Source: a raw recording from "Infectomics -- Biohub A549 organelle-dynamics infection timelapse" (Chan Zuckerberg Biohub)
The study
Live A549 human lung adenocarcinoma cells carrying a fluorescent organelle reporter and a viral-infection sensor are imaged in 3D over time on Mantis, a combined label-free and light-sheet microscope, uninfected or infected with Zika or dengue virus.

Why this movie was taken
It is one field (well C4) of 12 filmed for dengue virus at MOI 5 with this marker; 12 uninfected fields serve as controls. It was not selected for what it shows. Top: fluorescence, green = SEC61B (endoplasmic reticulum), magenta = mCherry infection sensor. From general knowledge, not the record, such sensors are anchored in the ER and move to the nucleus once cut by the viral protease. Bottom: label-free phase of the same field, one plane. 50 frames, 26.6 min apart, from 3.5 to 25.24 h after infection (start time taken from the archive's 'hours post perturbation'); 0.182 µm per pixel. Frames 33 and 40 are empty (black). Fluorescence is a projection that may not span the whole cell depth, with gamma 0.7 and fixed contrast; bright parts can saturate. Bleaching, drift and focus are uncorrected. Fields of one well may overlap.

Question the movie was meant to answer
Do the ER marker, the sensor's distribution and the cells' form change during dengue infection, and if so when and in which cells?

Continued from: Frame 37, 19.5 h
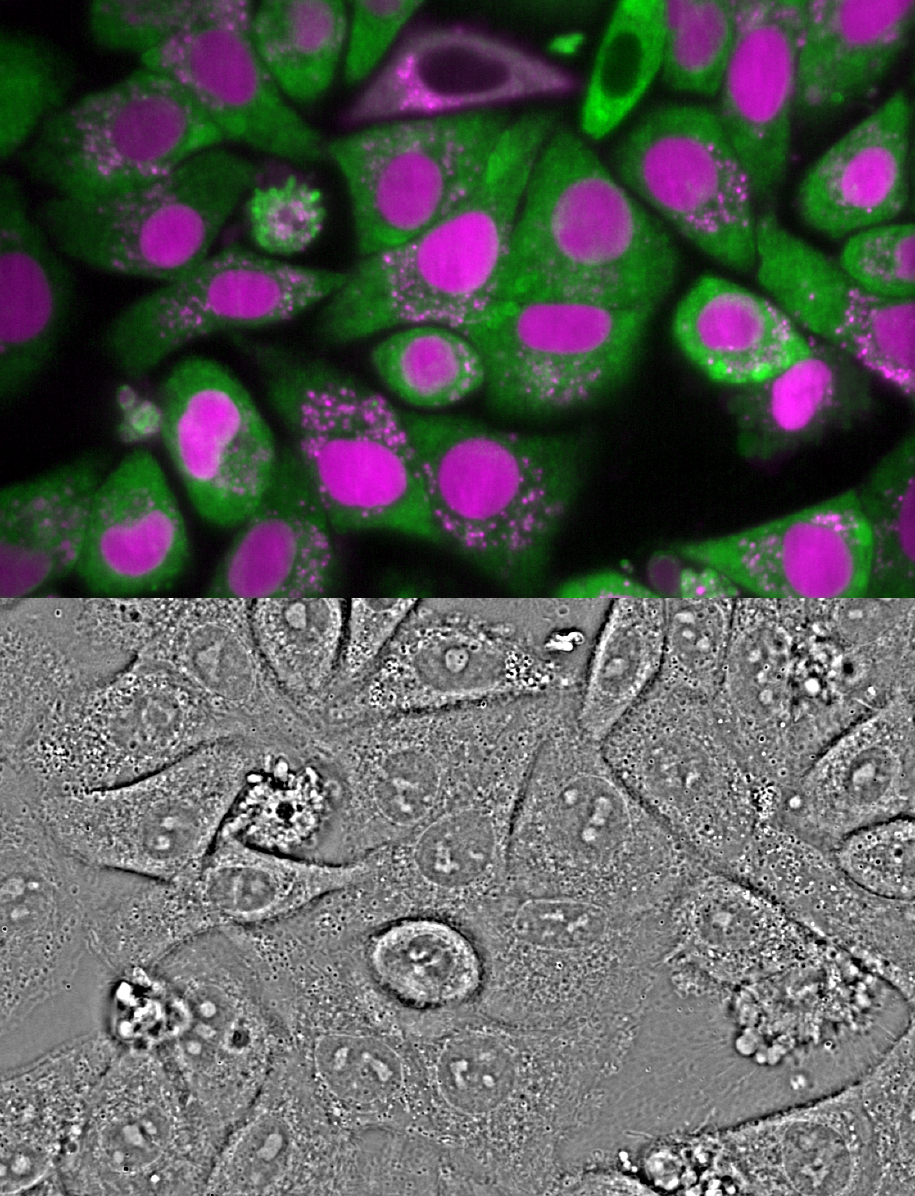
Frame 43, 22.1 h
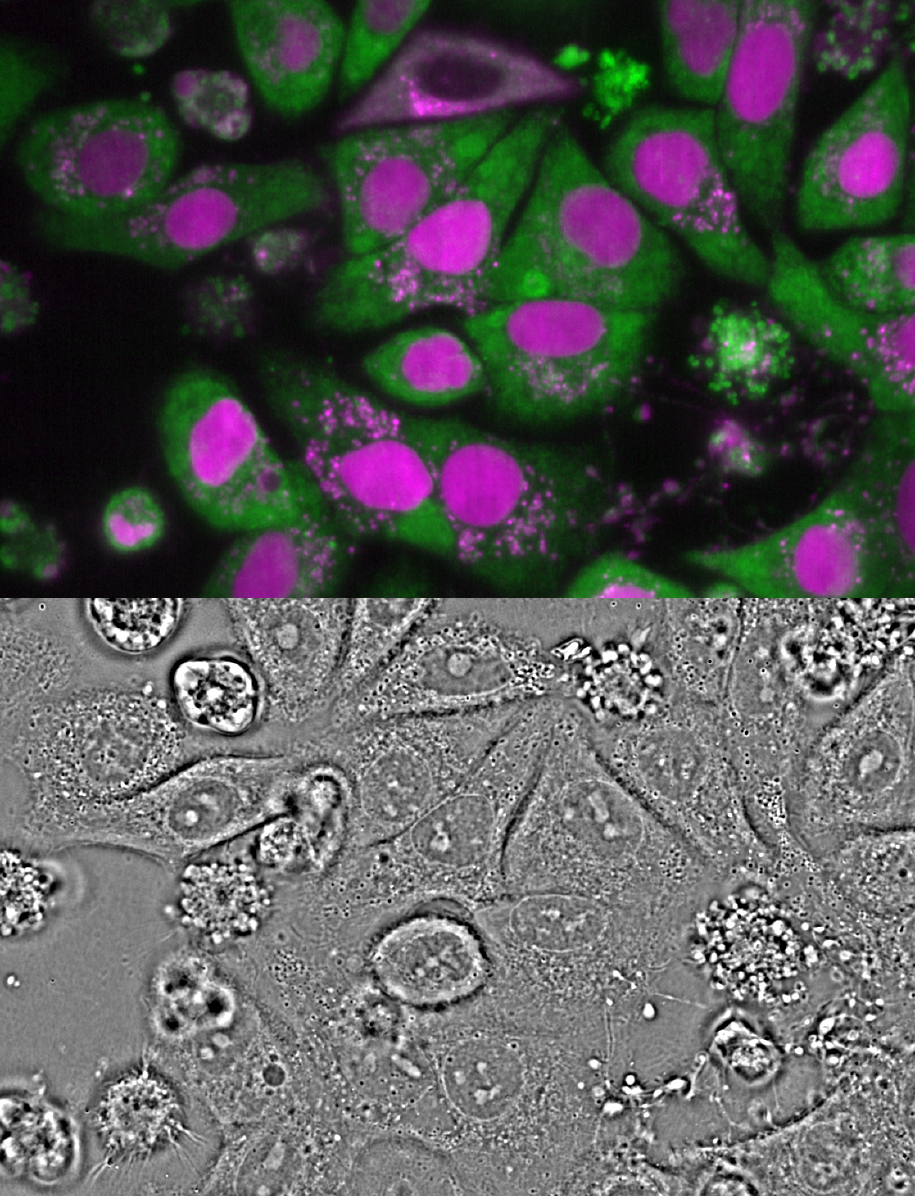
Death now sweeps through the population: at least six more cells collapse in under three hours, most of them with mCherry-filled nuclei. The upper-left responder shrinks and blebs by 20.4 h, the strongly SEC61B-expressing cell right of centre by 21.2 h, and the left-hand spindle cell by 21.7 h. One of the two lower-left daughters of the 8.4 h division also rounds up by 20.4 h, its mCherry drawn into a crescent, while its sister stays attached with a filled nucleus, so even cells sharing one mother part ways. Each goes from spread to collapsed within a frame or two, the speed expected of caspase-driven contraction. In the right-of-centre cell the ER breaks up into the blebs and the filled nucleus is no longer visible. Its SEC61B-poor neighbour first gathers mCherry into rounded bodies, probably nuclear fragments, then disintegrates by 21.2 h, perhaps through secondary necrosis.

The brightest ER cell also blebs, between 21.7 and 22.1 h. It shows almost no mCherry, so its dark nucleus leaves its infection status unknown. Dengue-infected cells without the sensor, in another well, also collapse over these hours while uninfected cells do not, so infection rather than the sensor is the likely cause.

The central responders keep intact nuclei, nucleoli and broadly distributed ER, so sensor release does not set a fixed countdown to death. The top-centre spindle cell remains dark-nucleated and alive.

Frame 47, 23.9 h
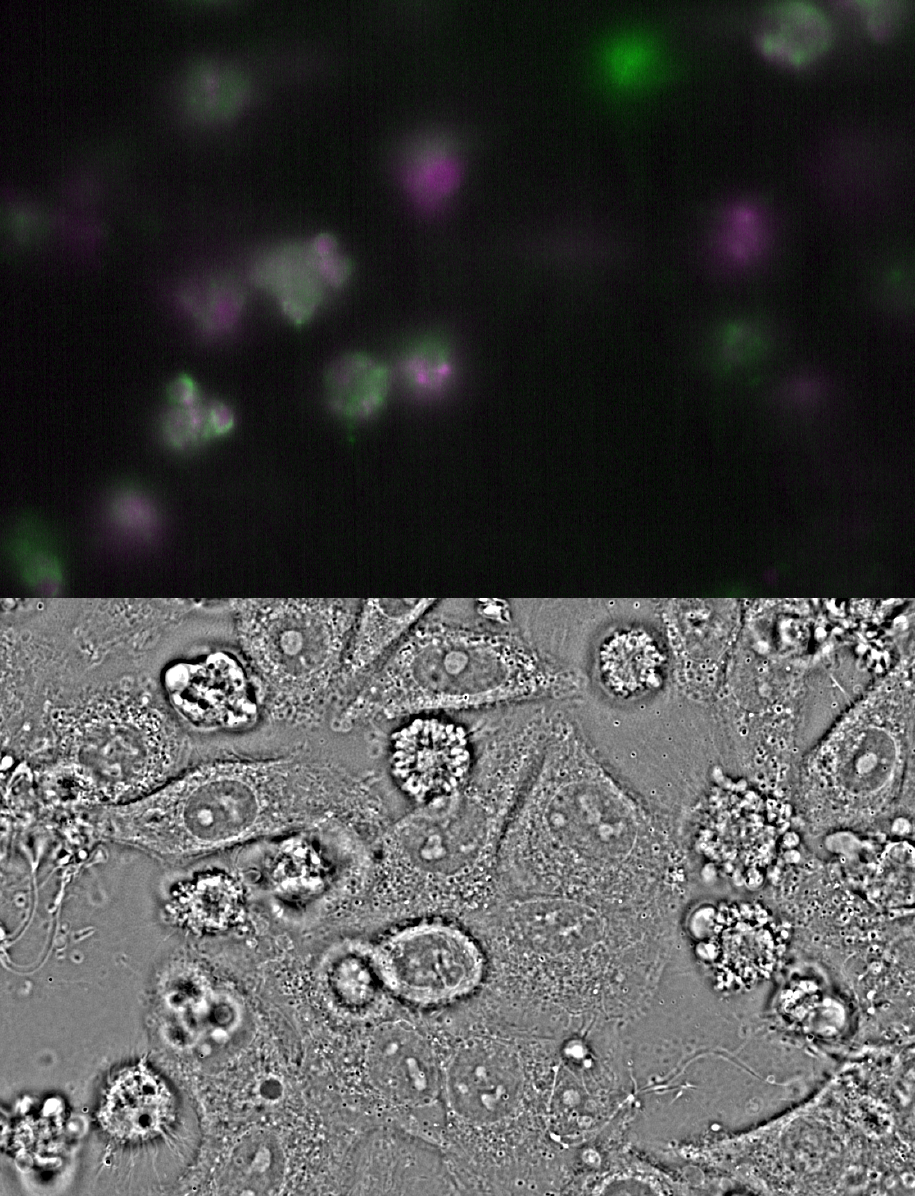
Death continues among cells that had released sensor. The lagging partner of the two central cells goes from spread at 23.0 h to a heavily blebbed body at 23.5 h, while its stronger partner stays attached. By 23.9 h the responder with clustered puncta, right of centre, has rounded and blebbed too, and so probably has a cell at the right edge.

The near-total fluorescence loss at 23.9 h is not protein loss or mass death: phase still shows the other central cells, the left-hand spindle-shaped responder and the top-centre spindle cell spread with nuclei and nucleoli, and another field of this well darkens at the same moment. The imaged depth has probably shifted above the monolayer, leaving mainly tall, dying bodies.

That shift is informative. The lagging partner's body looked nearly empty of nuclear mCherry at 23.5 h, yet a concentrated patch appears there now, so a nucleus missing from a blebbed body may only have lifted out of the imaged depth. ER and sensor cannot be judged in attached cells here.

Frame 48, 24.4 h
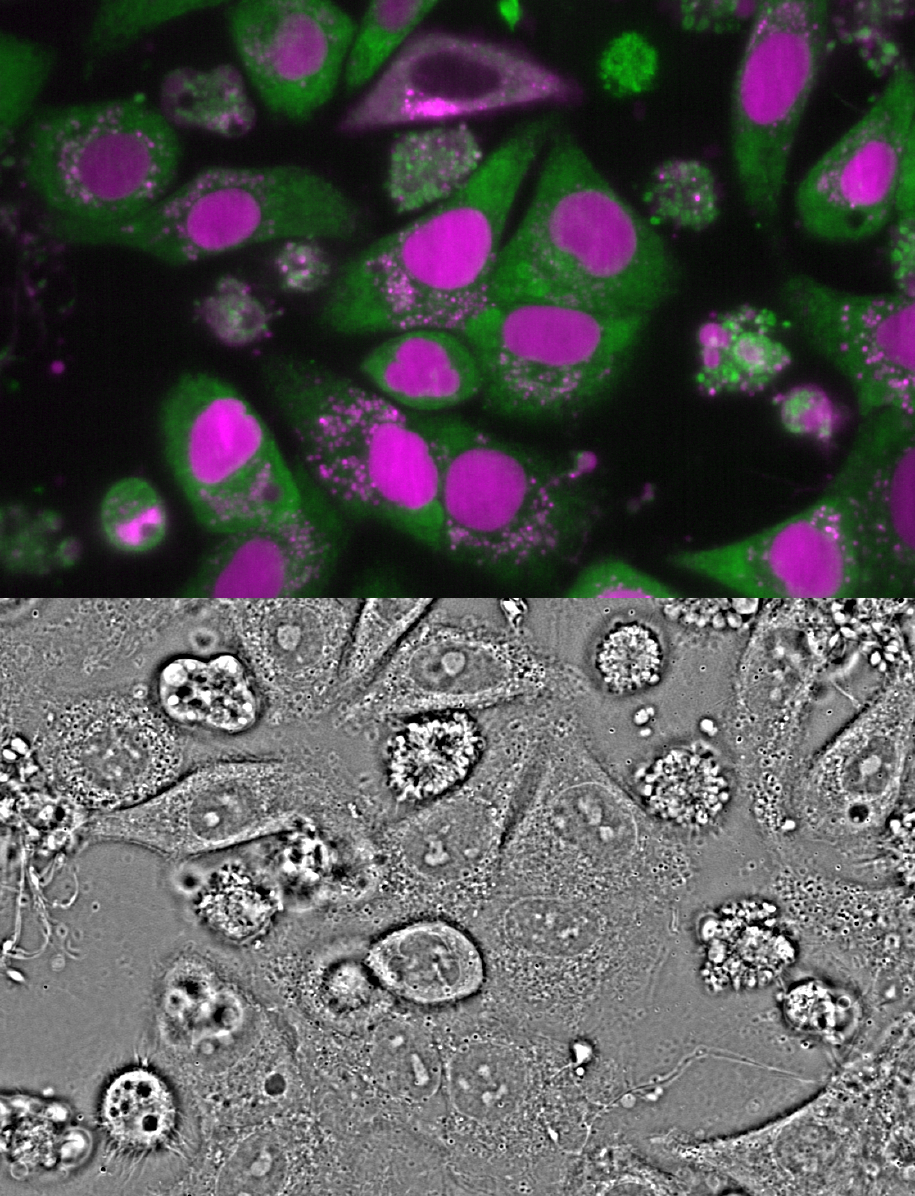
The monolayer is now split between responders that remain attached and cells already dying. With the attached layer back in the imaged depth, nearly all these cells hold mCherry in smooth-edged nuclei, while SEC61B still spreads through the cytoplasm. This supports a depth shift at 23.9 h. Even after many hours of presumed sensor cleavage, the ER shows no gross remodelling; vesicle packets would be too small to resolve here.

The top-centre spindle cell still excludes sensor from its nucleus and concentrates it in a bright juxtanuclear patch. It may be uninfected or have little protease, but its sensor may also be poorly cleavable or mislocalised.

Dying cells progress separately: the rounded lower-left cell, tethered by retraction fibres, becomes smoother and vacuolated, with mCherry in a compact patch, probably condensed nuclear material. The lagging partner's body again appears to lack a filled nucleus, supporting depth-dependent loss. Some blebbed bodies overlie attached cells, including the filled-nucleus cell at lower left, so phase alone can misassign deaths.

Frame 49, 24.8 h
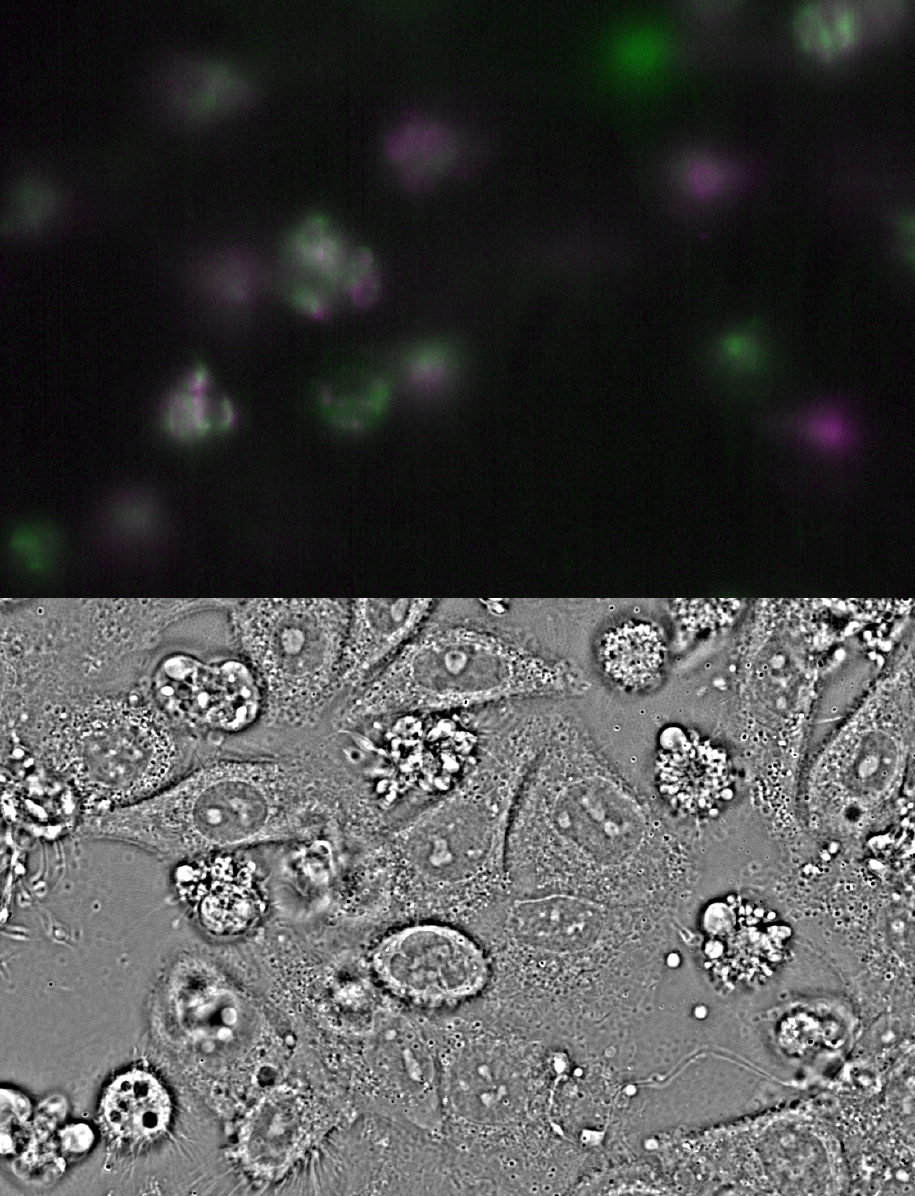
Death continues at the level of single cells rather than as one collapse. A responder at the lower left, spread with an mCherry-filled nucleus at 24.4 h, now contracts to a compact outline trailing retraction fibres. Its adhesions are probably yielding to cortical tension, but an early stage of death and reversible rounding look alike here. The compact central cell's edge is also more ruffled; it recovered from blebbing before, so this does not mark commitment.

SEC61B and mCherry have not been lost from the attached cells: phase still shows the top-centre spindle cell and most central responders spread, with nuclei and nucleoli, so the imaged depth has probably risen again. What remains in view includes fragmented ER and sensor in the body above the lower-left filled-nucleus cell, supporting overlap rather than that cell's own death.

Among older bodies, the one above the centre loosens into fragments, and one at right gains a pale, swollen envelope, perhaps membrane failure in secondary necrosis.

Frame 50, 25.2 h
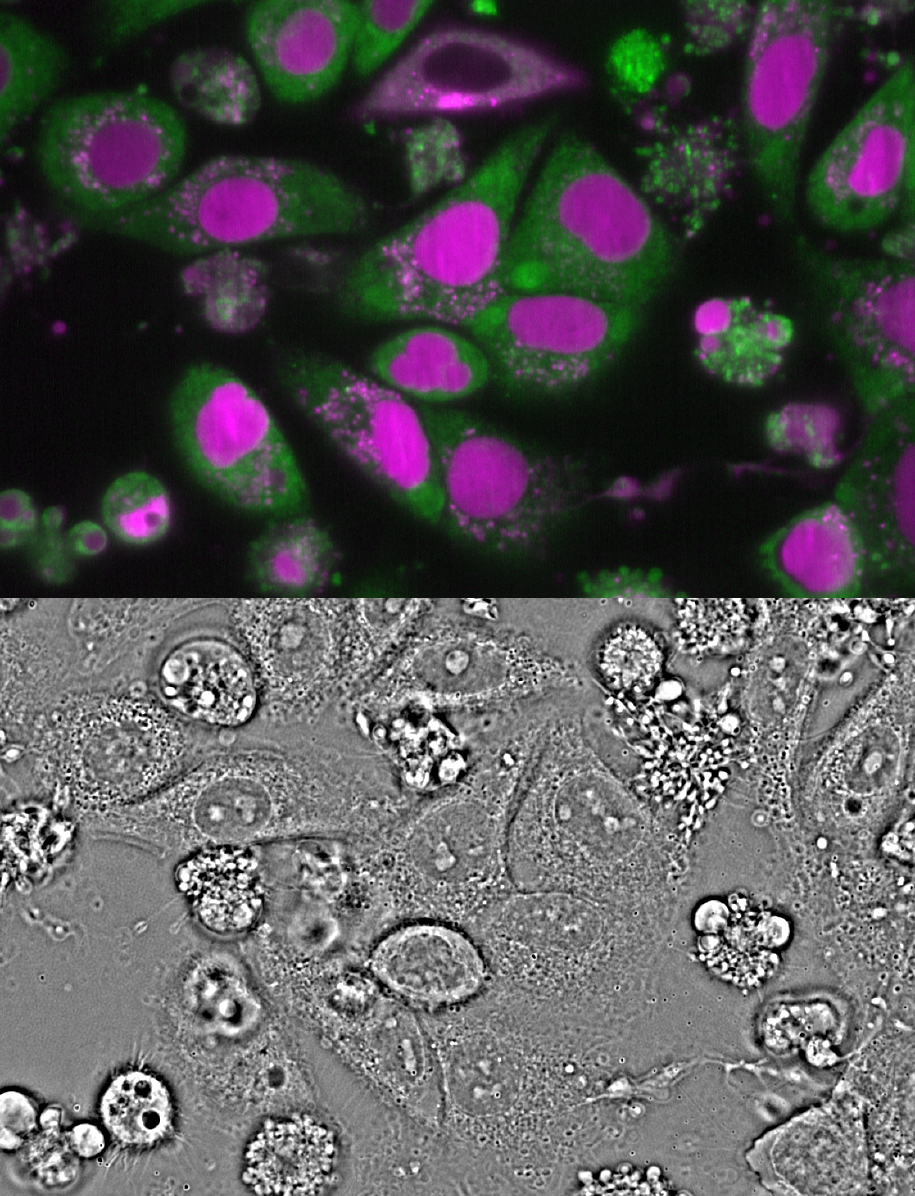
Dying cells advance while most attached responders hold. The lower-left responder that contracted at 24.8 h is now a round, heavily blebbed body, its mCherry reduced to a small central patch, probably a condensed nucleus. Its contraction was therefore probably early apoptosis. Another responder at the lower edge, attached with a filled nucleus at 24.4 h, is now a blebbed body too. By contrast, the compact central cell keeps a smooth outline and a lobed, mCherry-filled nucleus. A responder at lower right has pulled in to an angular shape with its nucleus still filled; its fate is open.

Older bodies lose integrity: one at upper right scatters into particles carrying SEC61B, and the upper-left one swells into a rounded, vacuolated envelope, as in secondary necrosis.

The attached layer's return to the imaged depth confirms that SEC61B and nuclear mCherry persisted. By the end, nearly all attached cells have released sensor without gross ER remodelling, while the top-centre spindle cell still excludes it. Deaths mostly follow release, and uninfected fields reach the same hour with dark nuclei and no such wave of collapse, which ties both to dengue infection, though neither viral protein nor caspase activity is seen directly.

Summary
Dengue translates its polyprotein at the ER, where the viral protease should cut the sensor and free mCherry to enter nuclei. At 3.5 h most A549 nuclei exclude mCherry, while SEC61B fills the cytoplasm and sensor sits largely in puncta. Nuclear mCherry rises from about 5 h, is clear in a first group by 6.2 h, spreads unevenly through 13.7 h and has largely levelled off by 16.8 h. Cells holding released sensor still divide, near 8.4 and 10.2 h, and refill daughter nuclei.

Death lags release. The first probable apoptosis comes at 11.9–12.4 h and the second at 16.8 h; deaths then accelerate from about 18 h, with at least six collapses between 19.5 and 22.1 h. Cells contract and bleb within a frame or two, and some bodies later swell or fragment, as in secondary necrosis. At 25.2 h many responders remain attached, with filled nuclei and a continuous ER.

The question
Largely answered. Sensor distribution clearly changes in nearly all cells (3.5, 6.2, 11.0 and 19.5 h), except the top-centre spindle cell; the brightest ER cell carries almost no sensor and cannot be scored. Three uninfected fields keep dark nuclei throughout, so release is infection-dependent, although the protease itself is not seen. Cell form changes mainly through death, from 12.4 h and especially after 18 h. Uninfected fields show no such collapses, while dengue-infected cells lacking the sensor collapse from about 17.6 h, so infection rather than the sensor is the likely cause. SEC61B shows no lasting reorganisation in attached cells: perinuclear patches form in three cells from about 14 h and disperse in at least two, and uninfected cells with indented nuclei have similar ones. SEC61B signal falls to about half, against about 60–70% in uninfected fields; shared bleaching and lost cells leave the small difference uninterpretable. Replication membranes would be too small to resolve. The fluorescence losses at 23.9 and 24.8 h are probably depth shifts: both reverse, and both hit another field of the well.

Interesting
1. The top-centre spindle cell makes abundant sensor yet excludes it from its nucleus throughout. Its puncta cluster at one side of the nucleus by about 8 h and have become a bright juxtanuclear patch by 22 h. Sensor-rich uninfected cells look alike in their dark nuclei and diffuse cytoplasmic sensor, so it may be uninfected or restrict replication; uncleavable or mislocalised sensor is also possible. The exclusion is certain, its cause unknown; staining for NS3 and viral RNA, with a Golgi marker, would separate these.

2. Release and death are loosely coupled: strong central responders outlive later ones, and of the two daughters of the 8.4 h division one collapses by 20.4 h while its sister is still attached with a filled nucleus at 25.2 h. Variable viral load or apoptotic threshold could explain this; ER stress is one candidate trigger, since dengue-infected A549 cells show phosphorylated eIF2α at 24 h (PMC2045667). I am confident of the variability, less of its cause; lineage tracking with a caspase reporter, caspase inhibition and single-cell viral RNA would test it.

3. The compact central cell blebs at 14.1–15.9 h, smooths by 16.4 h, blebs again from 18.1 h, and still survives to the end with a filled, lobed nucleus. This suggests repeated, reversible cortical contraction, or less probably recovery from sublethal caspase activity. Recovery is clear, mechanism a guess; myosin and caspase reporters, with ROCK inhibition, would distinguish them.

